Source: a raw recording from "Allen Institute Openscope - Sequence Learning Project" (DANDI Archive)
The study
Head-fixed mice on a running wheel passively watch three 2 s natural movie clips (A, B, C) while two-photon imaging records four visual cortical areas at two depths each. Random-order sessions precede and follow training sessions with the fixed sequence A-B-C.

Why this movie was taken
It is one of many recordings, not chosen for what it shows and possibly uneventful. It covers A-B-C repeats 8-18 of 500, 1 min into a training session, with 2 earlier training sessions on record. Awake male mouse, 139 days old, Cux2-CreERT2;Camk2a-tTA;Ai93(TITL-GCaMP6f); lateromedial visual cortex (LM), 163 µm deep. GCaMP6f in upper-layer excitatory neurons brightens when a cell fires. Left: fluorescence. Right: same field as dF/F against each pixel's median in this clip, black 0% to white +62%; flickering speckle is noise. Pixels 1.14 µm; 142 frames, 0-59.25 s, about 0.42 s apart, each averaging 4 raw frames, so fast events are blurred. Smoothed; motion-corrected by the authors; no bleaching correction. Stimuli are back to back: B is on at 0 s, then C from 0.8 s, A from 2.8 s, B from 4.8 s, repeating every 6 s. Mean running speed per 3 s is 6-22 cm/s.

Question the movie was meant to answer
Which cells in this field change brightness, when, and is there any relation to the repeating clips or to running?

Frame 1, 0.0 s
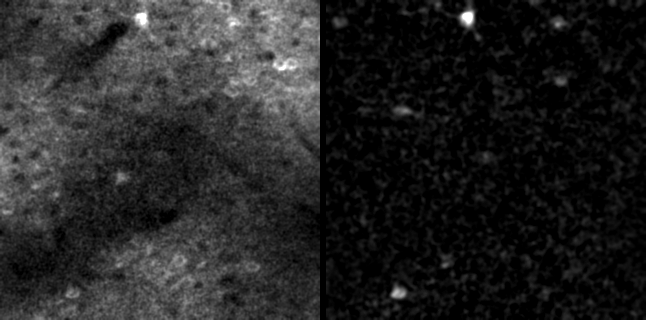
These are layer 2/3 excitatory neurons of area LM, a higher visual area that receives much of its input from V1. Spikes open voltage-gated calcium channels, and calcium binding makes GCaMP6f brighten within tens to hundreds of milliseconds and fade over roughly a second or less, so each transient outlasts the spikes behind it. Many somata appear as rings because the sensor fills the cytoplasm but is excluded from the nucleus, while axons and dendrites supply the diffuse glow between them. The dark elongated streak near the top is probably a blood vessel, and the broad dim zone across the middle is probably shadowed by vessels nearer the surface. The test is whether particular cells fire at the same point in successive A-B-C cycles, or instead follow running or spontaneous activity.

Activity is sparse at this moment, about 1.2 s into clip B. One soma beside the vessel is strongly active, bright in both fluorescence and dF/F, and a second near the lower edge is moderately raised, with a few fainter cells. The adjacent bright rings at upper right show almost no dF/F, so their brightness is mostly baseline, probably from high sensor expression or resting calcium. A single frame cannot link any of these cells to B.

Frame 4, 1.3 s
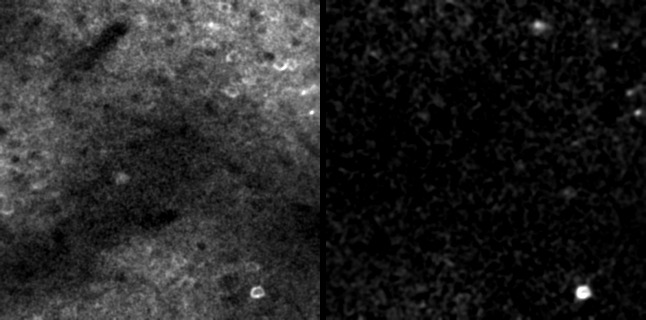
Layer 2/3 activity passes quickly from one small set of neurons to another as B gives way to C at 0.8 s. The vessel-side neuron stays bright through late B, then falls to a faint residue at 0.8 s that is almost gone by 1.3 s, so its firing had largely stopped around the switch. The active cell near the lower left loses its signal within one frame, as expected when a brief burst ends and calcium is cleared.

Other neurons take over. Around the switch, a soma at upper right, one near the right edge and one low in the field light up; only the first is still raised at 1.3 s, and weakly. A different lower-right neuron is now strongly active, about 0.5 s into C, its bright ring showing calcium-bound sensor in the cytoplasm. Two small spots near the right edge could be neurites or small cell profiles.

This timing fits clip-selective firing, but one transition cannot exclude spontaneous or running-related activity.

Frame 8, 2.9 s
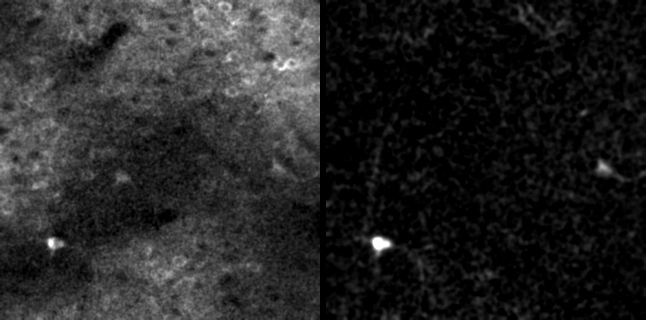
Layer 2/3 keeps passing activity between small groups of neurons through clip C. The lower-right neuron stays calcium-loaded to 1.7 s and is close to baseline by 2.1 s, consistent with a burst in early C that ended. A compact profile near the vessel flashes at 1.7 s, about 0.9 s into C, keeps a faint residue at 2.1 s and is gone by 2.5 s. The population is almost silent at 2.1 s, then several somata rise weakly at 2.5 s, at the end of C, including a pair of profiles at lower left.

At 2.9 s one of that pair, a compact lower-left cell, becomes very bright, and a tapered soma with a process appears near the right edge. The resting rings and vessel keep their appearance, so both are probably firing rather than being carried into focus, and the faint threads leading from the lower-left cell are probably its dendrites loaded with calcium. Both frames fall close to A's onset at 2.8 s. Because each frame averages about 0.4 s of imaging, the flash could be a fast response to A or firing driven by the end of C; one cycle cannot tell which.

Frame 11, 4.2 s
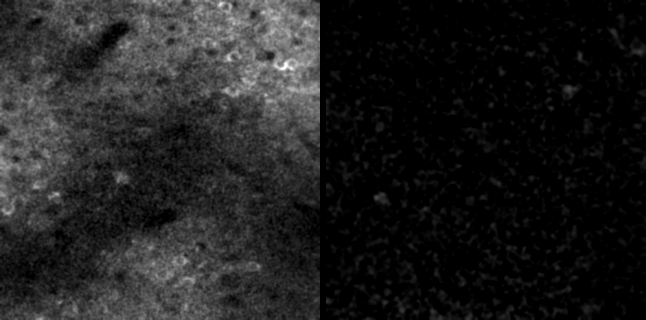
Two neighbouring layer 2/3 neurons at lower left fire in succession around the start of clip A, then the population falls almost silent. The lower cell, already bright at 2.9 s, dims stepwise through 3.4 and 3.8 s and is at baseline by 4.2 s. That graded decay fits calcium clearance and GCaMP6f unbinding after a burst. Its onset lies so close to the C-A switch that, with about 0.4 s averaged in each frame, the end of C and a quick response to A cannot be told apart.

The cell above it lights up between 2.9 and 3.4 s, up to 0.6 s into A, late enough for a visual response. Two thin processes leave its soma at the peak, probably dendrites loaded by back-propagating spikes, and they are lost by 3.8 s while the soma fades to a trace at 4.2 s.

The tapered right-hand soma halves by 3.4 s and is nearly gone by 3.8 s, a decay that also fits a brief burst. Small spots that flash for one frame elsewhere could be neurites. Whether the upper cell prefers A depends on the next A, at 8.8 s.

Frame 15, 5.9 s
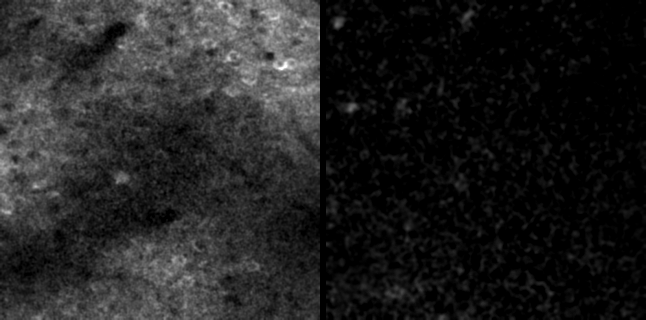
Layer 2/3 stays nearly silent through this stretch, apart from one short flash late in clip A. At 4.6 s, about 1.8 s into A, a compact cell low in the field brightens together with a smaller spot beside it, and the upper lower-left cell, down to a trace at 4.2 s, brightens again. All three are essentially gone by 5.0 s, just after B starts. One or a few spikes could do this: in other transgenic mouse neurons GCaMP6f fluorescence halves in about 0.14 s (PMC4177405), so little of a weak transient would survive to the next frame.

The first second of B recruits almost nobody. At 5.9 s, about 1.1 s into B, two cells near the left edge and a weak patch just beyond the vessel appear. This matches the clip phase of 0 s, and the patch overlaps the vessel-side soma that was so active then, so that neuron is probably beginning to respond, much more weakly. The surrounding rings show no clear sign of movement in depth.

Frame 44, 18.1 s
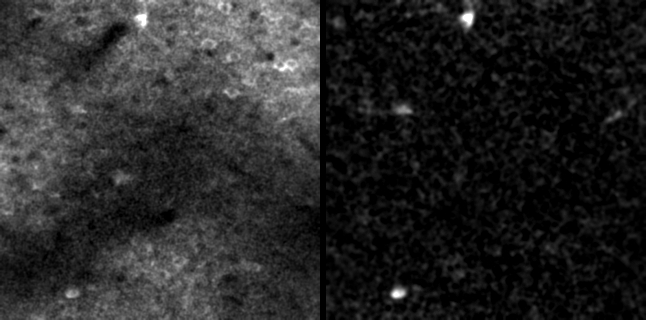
Some layer 2/3 neurons now seem tied to particular points in the clip sequence, though not all answer every time. The weak patch beyond the vessel grew to a moderate somatic signal at 6.3 s, 1.5 s into B, so the vessel-side neuron did respond in that cycle. At 12.2 s, also late in B, it barely rose, but at 18.1 s, 1.3 s into B, it is brightly calcium-loaded, with a cell near the lower-left edge of the field and a weaker one left of centre. Its response is variable, as is common in upper-layer cortex.

Early C also repeats: the low cell and then the lower-right neuron peak at 6.7 and 7.6 s and again at 13.0 and 13.4 s, the order seen around 0.8-1.3 s. Residues at 13.9 and 14.3 s fit calcium clearance.

Clip A gives the clearest repeat. At 8.8 s the lower cell of the lower-left pair blazes with its dendrites, the upper one joins at 9.2 s and outlasts it at 9.7 s, as in the previous A. At 14.7-15.1 s the lower cell fires again but the upper one stays silent; a third neuron immediately beside it lights instead at 15.5 s. The lower cell is therefore the steadier of the group. Running could still modulate response strength.

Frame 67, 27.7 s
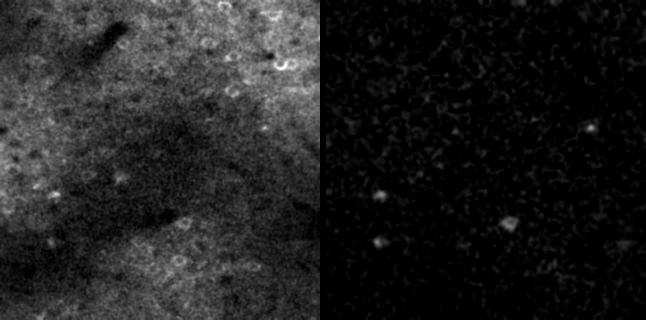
Layer 2/3 now shows an ordered relay locked to the clips, and clip A again provides its clearest part. At lower left, the lower cell of the pair peaks at 21.0 s and the upper at 21.4 s; at 26.9 s the lower one blazes again, its dendrites probably loaded by back-propagating spikes, and the upper follows at 27.3 s. Both are fading at 21.9 and 27.7 s, about 1 s into A. That order repeats 2.9-3.4 s. The lower cell rises right at A's onset, within the 0.4 s blur of a frame, so late C, a fast response to A or, less certainly, learned anticipation could drive it.

The vessel-side soma and its left-of-centre companion return at 24.0 s, late in B, as at 18.1 s, and the vessel-side cell peaks at 24.4 s. At 24.8 s, the B-C switch, the low cell fires again alongside a right-hand neuron with glowing dendrites. The lower-right neuron starts at 25.2 s and is stronger at 25.6 s, after the others.

The right-hand neuron keeps about a quarter of its rise at 25.2 s and almost none at 25.6 s, an ordinary GCaMP6f decay after a burst. Running alone would hardly reproduce this order, but could set response strength.

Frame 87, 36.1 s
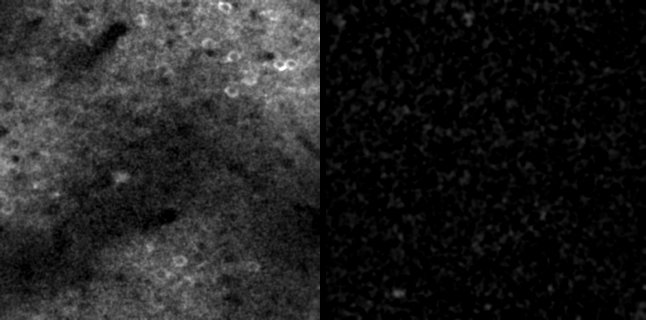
The clip-locked relay runs again in this layer 2/3 population, then nearly fails on the next B. At 30.3 s, 1.5 s into B, the soma just beyond the vessel blazes, as it did late in earlier B's. One of the adjacent upper-right neurons, almost all baseline at 0 s, now fires with it. Early in C, the low cell is strong at 31.1 s and the lower-right neuron follows, peaking at 31.5 s and leaving a weak calcium residue at 31.9 s. The lower-left pair returns with A: the lower cell peaks at 32.8 s and is fading at 33.2 s as the upper one rises. At 33.6 s the upper cell blazes together with a third neuron touching it, which fired at the same phase at 15.5 s, so three neighbours share this part of the sequence. A compact right-hand profile also active at 27.7 s reappears.

At 36.1 s, 1.3 s into B, the vessel-side neuron and its companions rise only slightly, about a tenth over baseline for the vessel-side cell. Its resting ring is still visible, so loss of focus is unlikely. Its input probably recurs, but synaptic variability, inhibition or behavioural state decides whether it reaches spike threshold. Mean running is 10-11 cm/s here against 18 cm/s at 30 s, which fits a state effect without showing one.

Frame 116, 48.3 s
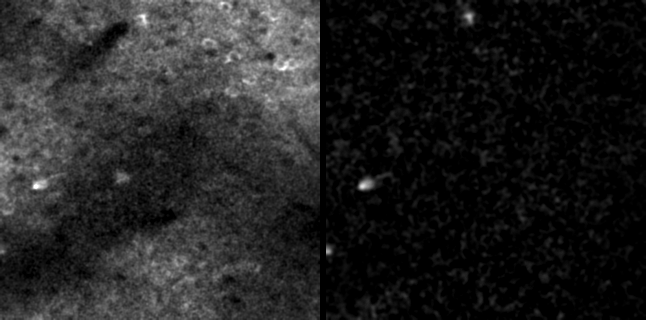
Layer 2/3 recovers its clip-locked order after the weak late-B response at 36.1 s. The low cell fires at 37.0 s, the lower-left pair fires in order at 39.1-39.5 s, and the vessel-side neuron with both companions returns moderately at 42.0 s. The lower-right neuron is heavily calcium-loaded at 43.3 and 43.7 s, 0.5-0.9 s into C, its regular phase. The lower cell of the lower-left pair starts to rise at 44.5 s and peaks at 45.0 s, just after A begins. At 45.4 s, 0.6 s into A, the pair's upper cell is only moderately raised, while the third neuron beside it blazes, along with neurons near the vessel, at upper right and mid-field. Such broad recruitment suggests strong drive by A, though arousal or running, averaging 17-20 cm/s here, may have added gain. Most have cleared by 46.2 s.

The soma beyond the vessel returns at 48.3 s, 1.5 s into B, with a left-edge profile also lit at 42.4 s, late in the previous B. The third lower-left neuron fires too, a process glowing. It was near baseline at 47.1 s, so this is a new burst, while the pair's upper cell stays silent. The third neuron therefore responds in both A and B, perhaps to shared features, whereas the pair keeps to A.

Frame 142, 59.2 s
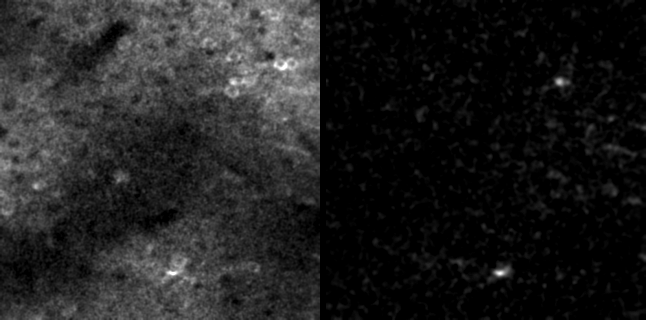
Layer 2/3 runs the clip sequence nearly twice more, mostly with familiar neurons in familiar order. At A's onset the lower-left pair fires at 50.8-51.7 s, lower cell first, with a neuron near the vessel. The soma beyond the vessel blazes at 54.2 s, 1.4 s into B, then fades through 54.6 s and is gone by 55.5 s, a decay that fits calcium clearance after a burst. The lower-right neuron follows 0.7 s into C. At 56.7-57.1 s the pair's lower cell fires again, but the upper one stays silent. The weak lower-left glow at 58.4-58.8 s belongs to the third neuron beside it, across the switch from A to B, which again shows its looser timing.

Early B now recruits cells clearly. The same low profile is active at 53.4 and 59.2 s, 0.6 and 0.4 s into successive B's. The strong upper-right neuron with a glowing dendrite at 53.4 s also fired at A's onset at 45.0 s, so it has no single phase; at 59.2 s the active profile is probably its neighbour.

Recurring phases favour visual drive with variable spiking, but a fixed order cannot separate this from learned sequence timing, and running's influence remains unresolved.

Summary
Layer 2/3 neurons in LM integrate visual input mainly from V1 with local inhibition and behavioural state, and only a few fire at any moment. GCaMP6f reports each burst as somatic brightening, sometimes with glowing dendrites, that typically falls to about a third within one 0.42 s frame. Over ten cycles, small groups fired as a loose relay. The vessel-side neuron and two companions fired late in B (0, 18.1 and 42.0 s), the low cell and then the lower-right neuron early in C (13.0-13.4, 31.1-31.5 s), and the lower-left pair around the start of A.

At lower left three neighbours must be told apart. The pair's lower cell fires in all ten cycles. The upper cell fires in eight, about one frame later, missing those near 15 and 57 s. A third neuron touching it joins some A's (15.5, 33.6, 45.4 s) but also fires late in B at 48.3 s, when the upper cell is silent.

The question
Partly answered. The relation to the clips is clear: the lower-left cell peaks within about 0.3 s of A's onset in every cycle. The low cell marks the B-C switch and the lower-right neuron early C (0.5-0.9 s in) in all ten, as does a compact profile near the vessel about 1 s into C. The vessel-side neuron recurs 1.2-1.6 s into B in eight cycles (0, 6.3, 18.1, 24.4, 30.3, 42.0, 48.3, 54.2 s) but nearly fails at 12.2 and 36.1 s. The upper-right neuron of 53.4 s has no single phase. In a training recording of the same field three days earlier, the lower-left, low and lower-right cells kept the same phases, so these are stable properties of the neurons. The fixed order still cannot separate responses to a clip from responses to the preceding clip or learned timing, and a random-order recording of this area, 12 µm deeper, does not show the lower-left cell. Running is unlikely to produce a 6 s rhythm. With only 3 s speed averages, the vessel-side response shows no reliable relation to it: it fails at 7 and 10 cm/s but is strong at 6 cm/s.

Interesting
1. Late-B neurons vary partly together: across ten cycles the vessel-side cell and its left-of-centre companion rise and fall together (rank correlation 0.74), but the companion near the lower-left edge does not clearly follow, and it is silent at 54.2 s when the vessel-side cell blazes. At 36.1 s the vessel-side ring is still visible, so loss of focus is unlikely. Shared input, inhibition or arousal could fluctuate. Confidence is moderate to low with ten cycles; correlate their amplitudes over all 500 with running and pupil size.

2. The lower-left neuron begins to rise in frames labelled up to 0.3 s before A. This is not good evidence for anticipation: each frame averages about 0.4 s, and in random-order recordings activity also starts to rise in frames labelled about 0.2 s before a clip that follows grey. A fast response to A or to the C-A change explains it as well. Sequence training can shift V1 layer 2/3 activity toward predictive, stimulus-locked firing (PMC10849505), so anticipation remains possible; raw frames and random-order sessions at this depth would decide.

3. Reliability differs between cells: the lower-left neuron never misses here or three days earlier, while the vessel-side neuron fails twice here and was clearly active in only three cycles then, though a slightly different depth could contribute. Stronger synaptic drive or closer feature match could explain this. Confidence is good for the difference, low for the cause; track both cells across sessions and record their inputs.

